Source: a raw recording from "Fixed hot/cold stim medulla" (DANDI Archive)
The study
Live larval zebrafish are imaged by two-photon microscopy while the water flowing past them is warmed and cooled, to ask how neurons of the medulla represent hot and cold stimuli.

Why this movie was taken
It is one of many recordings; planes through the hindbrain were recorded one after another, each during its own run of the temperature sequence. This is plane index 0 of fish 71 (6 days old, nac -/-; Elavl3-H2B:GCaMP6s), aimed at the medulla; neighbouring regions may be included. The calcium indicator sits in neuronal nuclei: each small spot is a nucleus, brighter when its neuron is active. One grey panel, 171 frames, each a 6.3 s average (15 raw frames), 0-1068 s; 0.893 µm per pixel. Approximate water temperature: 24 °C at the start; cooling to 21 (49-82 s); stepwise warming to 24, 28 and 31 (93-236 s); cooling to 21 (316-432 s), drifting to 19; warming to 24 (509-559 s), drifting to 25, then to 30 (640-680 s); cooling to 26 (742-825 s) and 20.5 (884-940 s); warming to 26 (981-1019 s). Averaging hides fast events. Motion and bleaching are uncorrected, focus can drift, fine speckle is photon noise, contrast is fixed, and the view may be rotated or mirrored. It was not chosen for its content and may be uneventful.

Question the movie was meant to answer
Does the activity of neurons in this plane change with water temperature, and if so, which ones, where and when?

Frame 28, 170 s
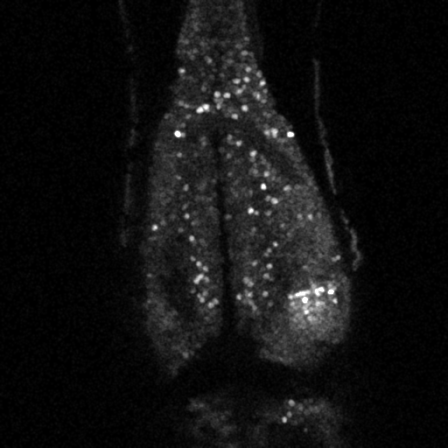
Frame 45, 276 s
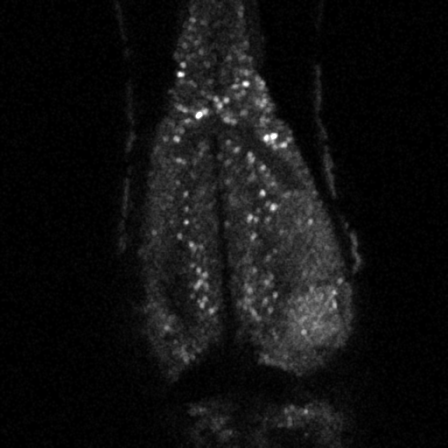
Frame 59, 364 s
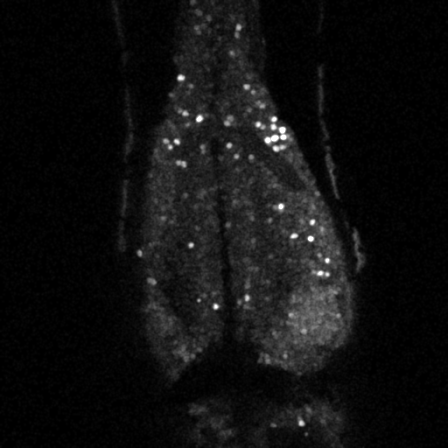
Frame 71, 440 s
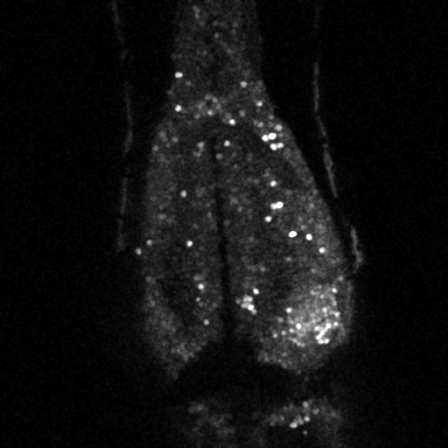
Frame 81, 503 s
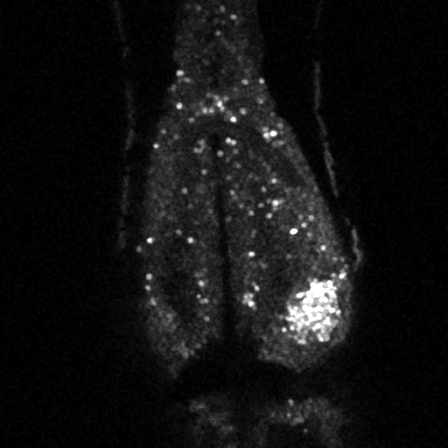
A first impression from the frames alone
The lobe seems divided: caudal border in warmth and after bouts, rostral and lateral part in deep cold. Seen: at 151-333 s (level 24 °C, warming, warmth, early cooling) bright nuclei concentrate in the caudal border row and the caudal part of the lobe. At 427-484 s and 911-974 s (deep cold) they concentrate in the rostral and lateral lobe while the border row is mostly dark. The 88 s cold response also reaches far rostrally. The notes treat the lobe as one population with mixed drives. Two neighbouring compartments with different inputs could explain why it looked both cold-linked and warm-active. Exceptions: 503 s engages nearly all of it, and 697-729 s lights both parts. Inference: separate thermal and motor or sensory mossy-fibre territories, if these are granule cells. Temperature-linked tilt could also favour one edge.

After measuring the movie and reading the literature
Cold-driven zone in lobe; warm zone unproven
In a larval fish's small bright hindbrain lobe, cold water drives most neurons, most strongly away from the tail-facing edge; nuclei at that edge look brighter in warmth, but the tissue shifts with temperature, so that warm preference may only reflect a changed imaging plane.

What decides the second half of this claim is movement in depth, and it came out against it. Tissue texture differs between warm and cold epochs (0.52-0.65, versus 0.92 within a temperature). A plane index taken outside the lobe follows temperature (r -0.82) and explains the caudal group better than temperature does. Among frames in the warm plane only 5 of 31 nuclei rise with warmth, without a significant gradient. No z-stack or static marker is available to measure depth directly.

The picture itself is real. Clustering 41 nuclei without position gave 27 cold-active nuclei, rostral, medial and lateral, and 14 others, mostly a caudal band with interior members. Held out after 600 s, 27 of 29 cold-preferring and 9 of 12 warm-preferring nuclei kept their preference. But a circular time-shift gives p=0.064 for the gradient.

The cold half stands. All 26 nuclei of the main cold cluster anticorrelate with temperature, and 21, 26 and 25 of 26 rise in the three coolings. In the cold plane they are bright below 21.5 °C (1.41) and dim at 24-27 °C (0.27), the latter on only 7 frames. There, 28 of 31 lobe nuclei rise with cold, more strongly rostrally (rho 0.52). The same plane-controlled gradient appears in both lobes of fish 88 (0.77, 0.79) and in fish 71 plane 4 (left 0.47; right 0.34, p=0.052). Fish 62 disagrees in the uncorrected analysis. Fish 76 and plane 14 were not testable.

The caudal group is poorly described as warm-driven: 7 of 14 have r>0.25 with temperature, 3 of 14 rise in the last warming, and the same 24 °C gives very different levels. It rises one frame after bursts in 11 of 15 events (p=0.026), the cold group in 8 of 15; the lag was one of several, and without a tail record 'after bouts' is a proxy. All 14 fire at 503 s, so active cells lie at those positions in the cold plane too; this argues against their simply leaving it. Fish 88 shows some caudal warm rise within its warm plane (15 of 33, 10 of 29).

Averaging to 6.3 s hides latencies and bout timing but cannot make a spatial split; single-plane sampling with depth drift can, and may have made the warm half.

Seen: graded cold drive. Untested: its inputs, cell type, and any motor or warmth drive caudally. PMC5701187, the nearest paper opened, found weak spatial gradients of response sign in other granule cells with visual stimuli. What is left as new is the cold gradient in this lobe, in two fish; no paper for this dataset was found.

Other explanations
1. Temperature-linked axial shift makes the warm zone (about 45% as its main cause). For; cold-group nuclei also have little spot contrast in warmth (median 1.005, vs 1.54 in cold), as expected if out of plane or simply inactive. Against: 14 of 14 caudal-group nuclei light at 503 s in the cold plane, so those positions hold active cells there; in fish 88 a caudal warm rise survives inside the warm plane (15 of 33 and 10 of 29 nuclei, rho -0.58 and -0.55). As cause of the cold zone: about 10%, since it is dark at 24-27 °C in the cold plane, though on only 7 frames. The index may itself hold residual activity or indicator temperature effects.
2. Lateral drift (about 5%): frames matched to within 1 px keep the map (rho -0.63); this does not test axial drift.
3. History, adaptation or arousal modulates the caudal group (about 50%, can coexist). For: 1.18 at 126-145 s (23.6 °C) vs 0.25 at 566-635 s and -0.02 at 830-880 s (about 24.5 °C). Plane shift could also contribute (830-880 s lies in a colder plane).
4. Caudal cells belong to an adjoining nucleus (about 30%): warm cells in plane 4 and fish 88 lie partly beyond the brightest tissue.
5. Salt-and-pepper mixing (about 5%): against, checks.

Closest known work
Nearest opened: PMC5701187 (passages): larval zebrafish corpus cerebelli granule cells in optokinetic behaviour; nearby cells more correlated, weak spatial gradients in response sign. Same: spatially graded response sign. Differs: visual stimulus, and eminentia granularis and lobus caudalis were not reliably labelled. Left as new: a temperature (cold) gradient in a caudolateral-type lobe.
PMC11255392 (passages): luminance ON (57%) and OFF (43%) granule cells; state and transition coding. Differs: light, not temperature.
PMC6374073 (passages): Purkinje cells in three rostrocaudal regions; states granule cells are strongly locomotor driven. Cites Knogler 2017, whose title calls granule-cell representations spatially organized; not opened.
PMC4599943 (passages): eminentia granularis and lobus caudalis granule cells differ in axons; anatomy only.
PMC11105118 (passages): thermoregulation review; trigeminal-brainstem circuits in zebrafish, no cerebellar passage found.
PMC6078794: attempted, not available.

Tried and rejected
Rejected: my first conclusion that movement was excluded; it tested lateral shift only, and the later plane test overturned it for the warm half. Local patch registration was inconsistent with global; global used. Removing frames 79-83, and burst frames plus the three after, leaves the map (rho -0.69). Pre-rise dip in the caudal group (-0.18) not significant. Main left lobe: 12 nuclei, no trend. Saturation 0.04%, no duplicated frames. Mean trace correlation in fish 76 0.75-0.87. A P-matched test had only 6 and 11 frames and unequal planes (0.69 vs 0.36): 25 of 26 cold-group nuclei kept their preference but only 6 of 14 caudal ones did.

